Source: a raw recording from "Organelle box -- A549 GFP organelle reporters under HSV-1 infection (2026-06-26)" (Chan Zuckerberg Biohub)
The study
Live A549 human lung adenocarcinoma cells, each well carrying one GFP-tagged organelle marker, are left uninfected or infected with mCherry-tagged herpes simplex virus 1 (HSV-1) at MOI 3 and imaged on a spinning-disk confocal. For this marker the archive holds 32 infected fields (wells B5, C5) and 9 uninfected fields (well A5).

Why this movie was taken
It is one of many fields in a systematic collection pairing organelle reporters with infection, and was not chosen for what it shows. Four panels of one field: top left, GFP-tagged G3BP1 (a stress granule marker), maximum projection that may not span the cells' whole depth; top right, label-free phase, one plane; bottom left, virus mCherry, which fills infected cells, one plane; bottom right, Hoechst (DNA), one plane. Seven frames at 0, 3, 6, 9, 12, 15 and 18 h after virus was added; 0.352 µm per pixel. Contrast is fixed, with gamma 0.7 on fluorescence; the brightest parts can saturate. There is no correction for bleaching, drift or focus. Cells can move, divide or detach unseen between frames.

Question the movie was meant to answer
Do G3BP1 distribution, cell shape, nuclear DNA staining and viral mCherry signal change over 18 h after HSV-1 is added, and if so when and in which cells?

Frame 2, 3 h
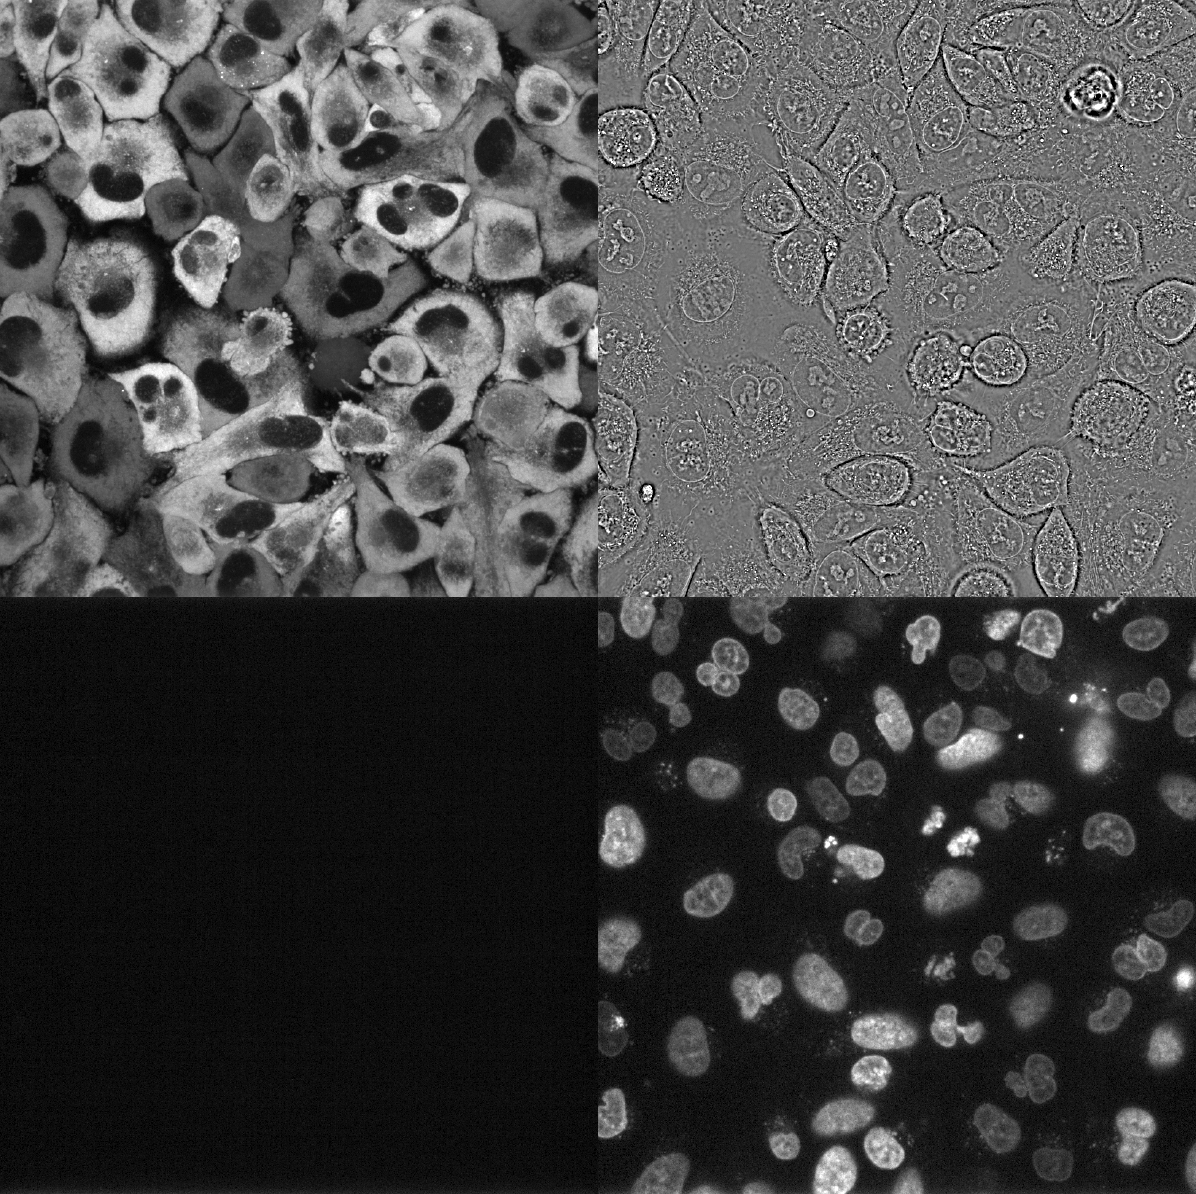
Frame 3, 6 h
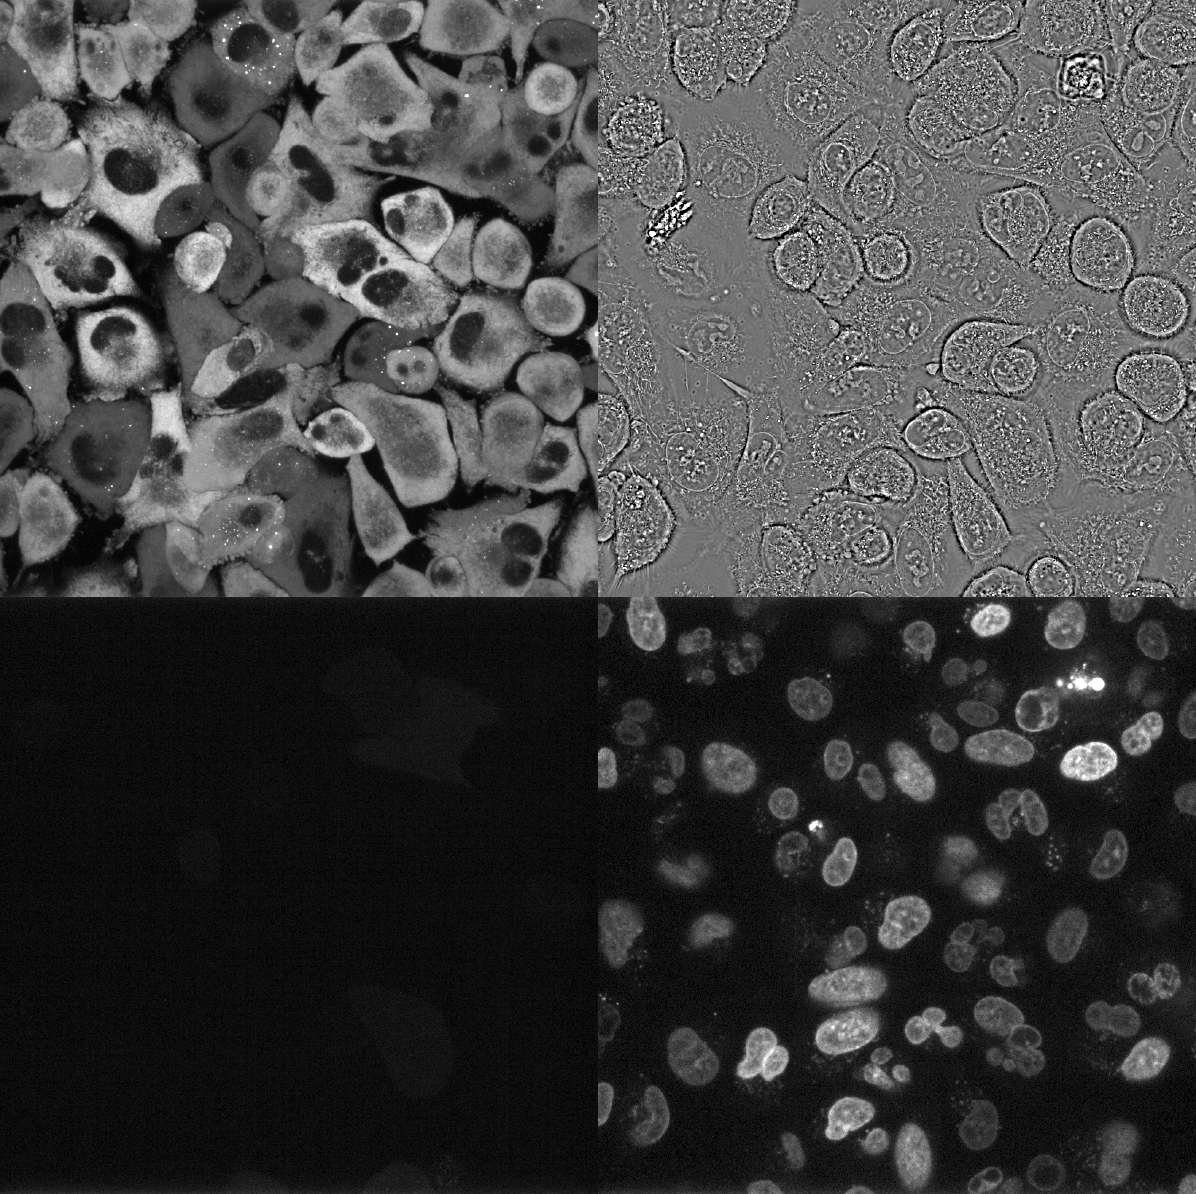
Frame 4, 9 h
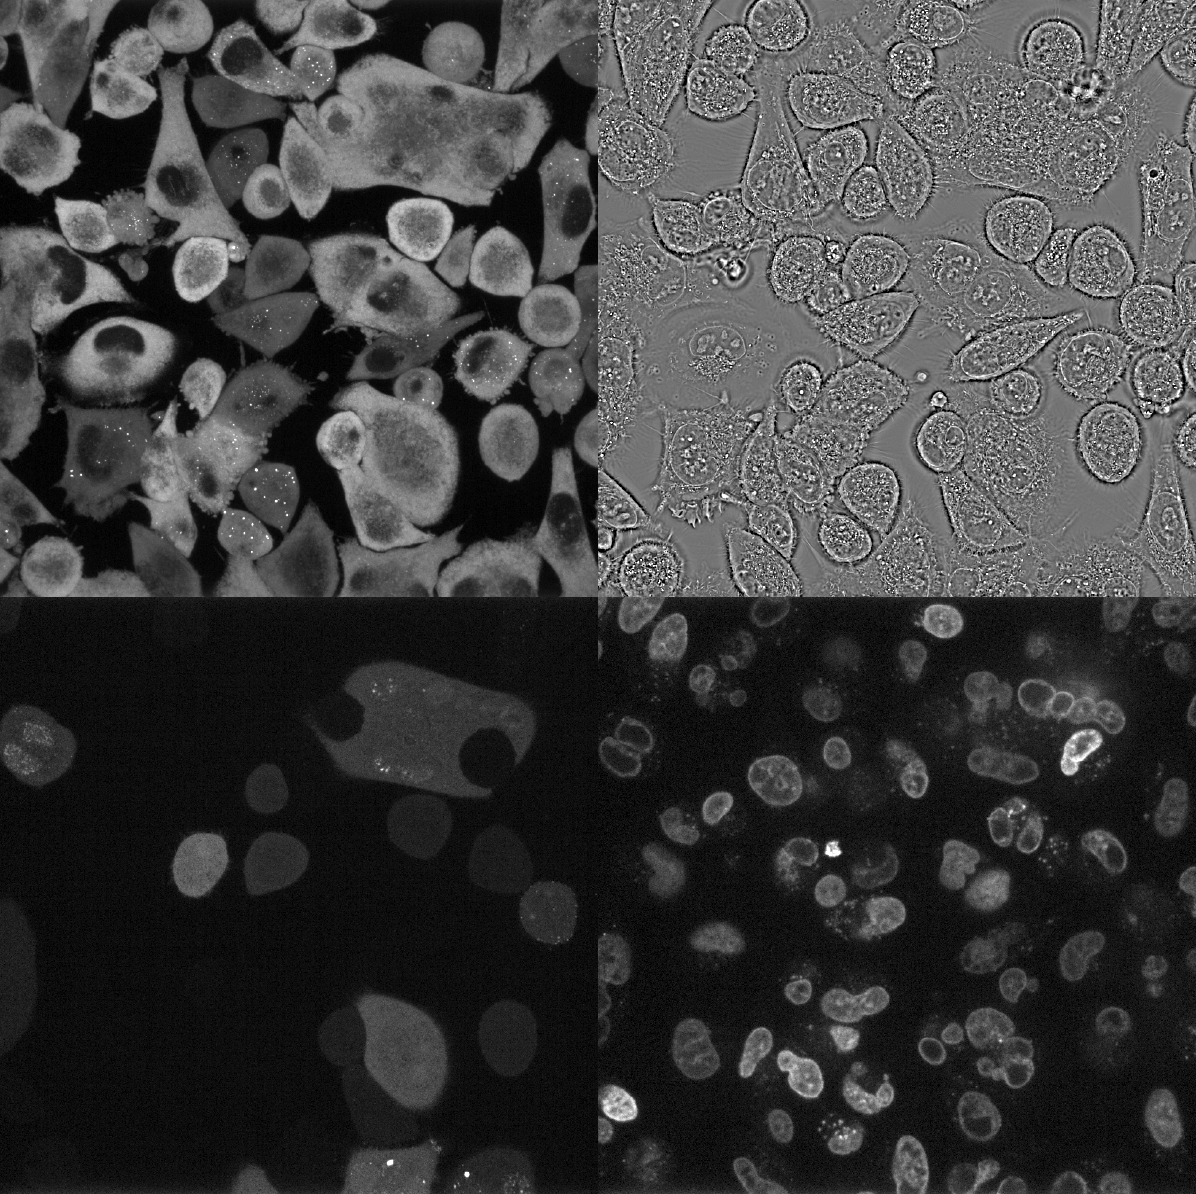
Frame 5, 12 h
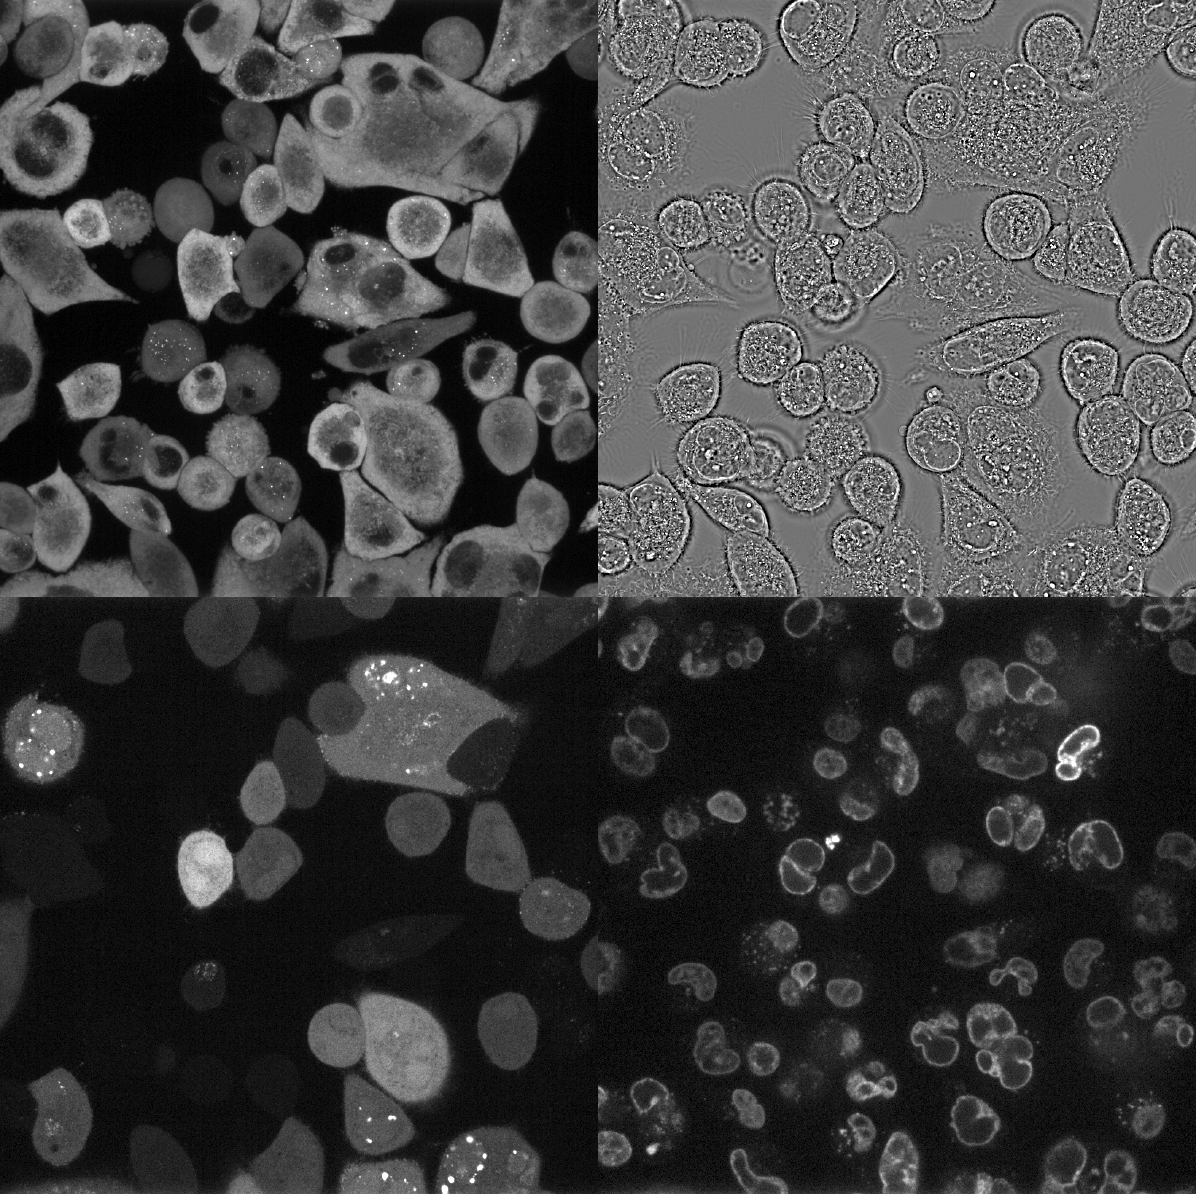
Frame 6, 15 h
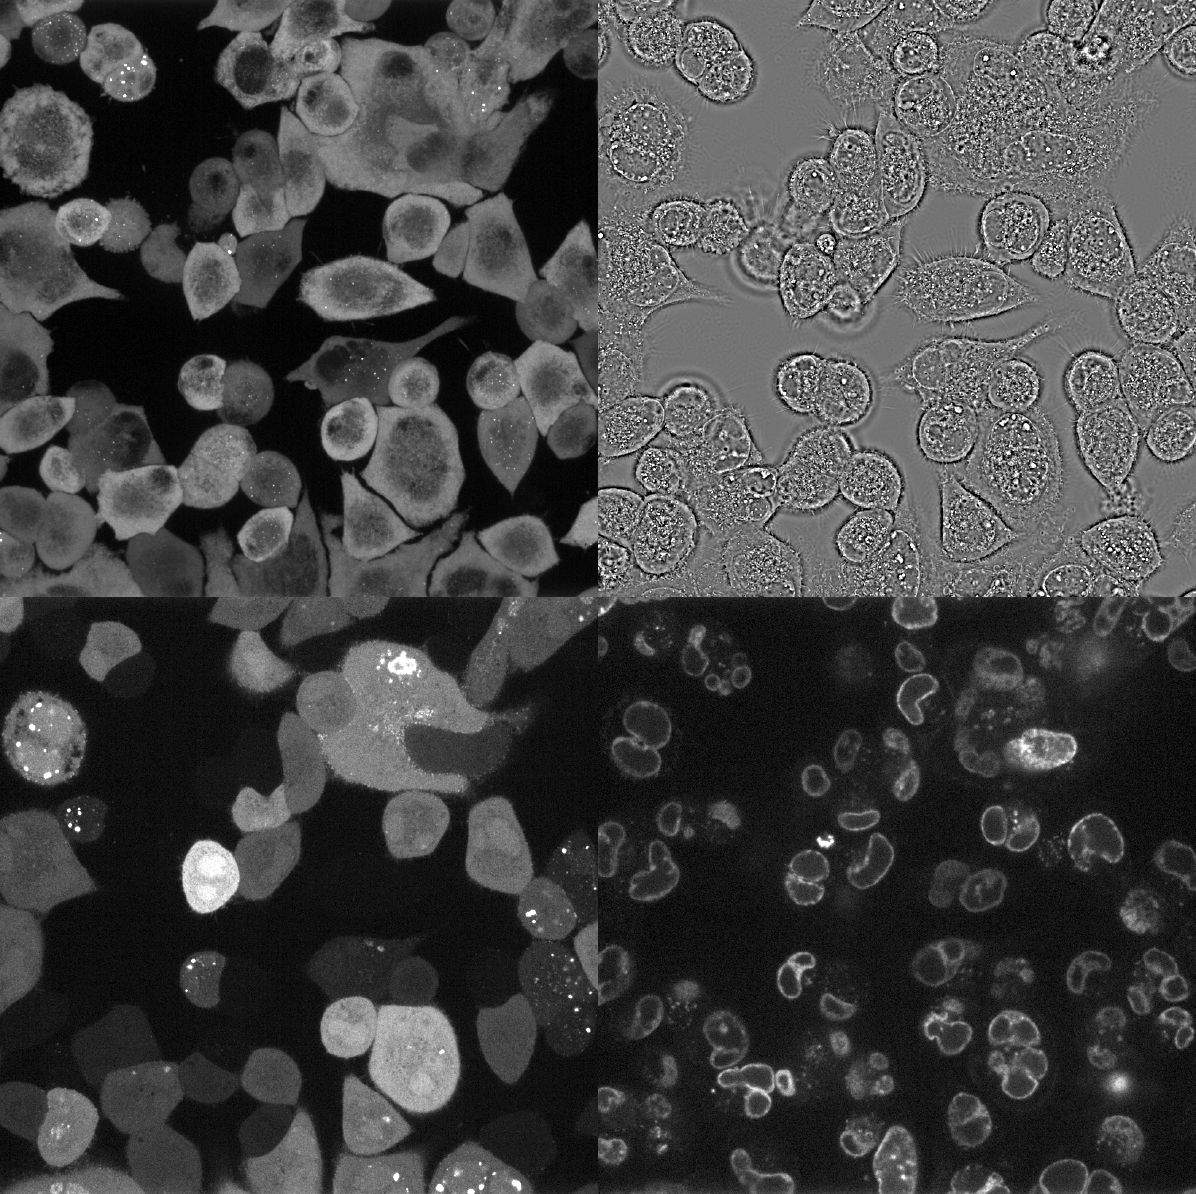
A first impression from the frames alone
G3BP1 loses nuclear exclusion across the sheet, often before viral mCherry is detectable. Seen: sharp dark nuclei at 0 h fill in. The earlier notes measured the signal over nuclei at about 0.17 of nearby cytoplasm at 0 h, 0.63 at 6 h and 0.82 at 15-18 h, with exclusion kept in uninfected fields. Flat cells take part, and one lost its nuclear hole as its Hoechst became a rim while mCherry was barely visible. Known from other work cited in the notes: G3BP1 can colocalise with ICP0 and ICP4 in HSV-1 nuclei. Inference: G3BP1 either enters infected nuclei through an early viral activity or leaks in through altered nuclear transport. Moving a granule scaffold away from cytoplasmic mRNA could also help explain why granules stay sparse. Overlying cytoplasm in the projection contributes in rounded cells.

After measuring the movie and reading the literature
Dark nuclei fill in; rounding explains part
After herpes infection the dark nuclear holes in a green stress-granule protein fade in most measured cells (232 of 283 nuclei at 9 h against 5 of 73 without virus), but the images flatten the cell's depth and cells round up, so entry of the protein into the nucleus is possible, especially later, but not shown.

The test that would decide this, single optical planes through nuclei, could not be run on these movies. The GFP image is a maximum over depth, and cytoplasm lying over a nucleus can hide its dark hole without any protein entering.

The observation itself holds. G3BP1 is normally cytoplasmic, so nuclei start as dark holes. At 9 h, 232 of 283 measured nuclei in four infected fields have a nuclear-to-cytoplasmic ratio above 0.4, against 5 of 73 in two uninfected fields. In the main movie the median rises from 0.12 at 0 h to 0.55 at 6 h and about 0.7 at 15-18 h. Hole loss can precede detectable viral mCherry: 39 of 151 reporter-negative nuclei at 3 h and 72 of 139 at 6 h, against 14 of 249 control nuclei.

What it means is open. Phase contrast over the nucleus, my proxy for rounding, predicts hole loss in infected cells (rho 0.65-0.76 at 0-6 h) and in uninfected ones (0.40-0.71). The few infected nuclei that still look flat at 6 h are nearly as dark as controls. Among tracked nuclei that began as holes, up to 6 h only 2 of 22 filled without a phase rise, against 12 of 39 with a clear one. So rounding probably explains much of the early loss.

It does not explain everything. Against their own 0 h behaviour, infected nuclei exceed prediction 1.18-fold at 3 h, 1.69-fold at 6 h and 2.13-fold at 9 h; reporter-negative ones are 1.51-fold above at 6 h. With controls as reference the 6 h excess is only 1.25-fold, so its size depends on the reference. After 6 h, 9 of 28 tracked holes filled without a phase rise, and 0 of 51 such control nuclei did. The darkest fifth of nuclei also roughly doubles in absolute GFP by 12-15 h. Partial nuclear entry from about 9 h is my inference, at about 60%; the proxy saturates and the models explain about half the variance.

Exclusion is not lost everywhere: 28 of 145 strongly reporter-positive, rim-stained nuclei at 18 h stay below 0.4, which argues against uniform collapse of the barrier. Specific capture, leak and changed transport were not tested.

Nuclear G3BP1 in HSV-1 infection is already in print, in Vero E6 cells at 12 h, colocalised with ICP0 and ICP4 (PMC11998503). What could be new is live timing in A549 cells, unproven here. The idea that it explains sparse granules is also untested; GFP puncta do appear in some infected cells.

The record says GFP was acquired as 3D stacks. Planes through nuclei at 3, 6 and 12 h would separate entry from overlap.

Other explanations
A. Specific capture by ICP4/ICP0: fits PMC11998503. Against: most nuclei stay at or below cytoplasm (N/C >1.1 in 4-14% from 6 h, a check, and ring values can cross cell borders). No viral protein stained; untested. About 30% as contributor.
B. General loss of the transport barrier: fits partial, level filling. Against a uniform loss: 28 of 145 strongly mCherry-positive rim nuclei stay below 0.4 at 18 h. No free-GFP control; untested. About 20% as contributor.
C. Cytoplasmic GFP decline over fixed haze: contributes, since ring GFP halves; not sufficient, since absolute nuclear signal rises 2-3 fold.
D. Focus or stack drift alone: controls on the same timetable barely change; under 10%, though a well-specific depth difference cannot be excluded.
E. Mitotic envelope breakdown: high N/C in control mitoses, but filled infected nuclei shown have interphase or rim Hoechst; under 5%.
F. Segmentation error: holes vanish by eye too; minor.

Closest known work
Nearest: PMC11998503 (opened). Pseudorabies IE180 takes G3BP1/2 into the nucleus; in HSV-1-infected Vero E6 cells (MOI 1, 12 h) ICP0 and ICP4 colocalise with nuclear G3BP1 (Fig. 2D, by text and caption). Same: virus, protein, direction. Differs: fixed antibody staining, Vero cells, one HSV-1 time. Left as new: at most live timing in A549 relative to the mCherry reporter, and cell-to-cell variation, both unproven because of projection.
PMC13431489 (passages opened): G3BP1 in DNA sensing and HSV-1; passages seen do not report nuclear G3BP1.
PMC5676043 (passages opened): 400 tagged host proteins imaged live in HSV-1-infected H1299; passages seen report SLTM and YTHDC1 redistribution, not G3BP1.
PMC9327678 (not opened; search abstract): nuclear sequestration of PABPC1 with viral transcripts linked to vhs; an analogous RNA-binding protein.

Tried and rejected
- Cell area as flatness control: cells >7000 px fill to 0.55-0.64 from 9 h, which favours entry, but the bin contains merged cells and syncytia that may be tall; not relied on.
- mCherry-negative status as proof of an early effect: such cells can already be rounding.
- Filled-to-hole reversals as a geometry test: only 4, too few.
- The first reader's flat cell: not identified with certainty. In one gallery a very flat cell kept its hole at 9 h and lost it after contracting by 12 h (identity across the gap inferred). Yet 9 of 28 tracked holes after 6 h filled without a phase rise, which goes against a pure rounding account.
- Hoechst edge sharpness as depth proxy: correlates to 6 h, fails later.
- Not runnable: optical sections, lamin or ICP4 stain, free-GFP control, viral mutants.

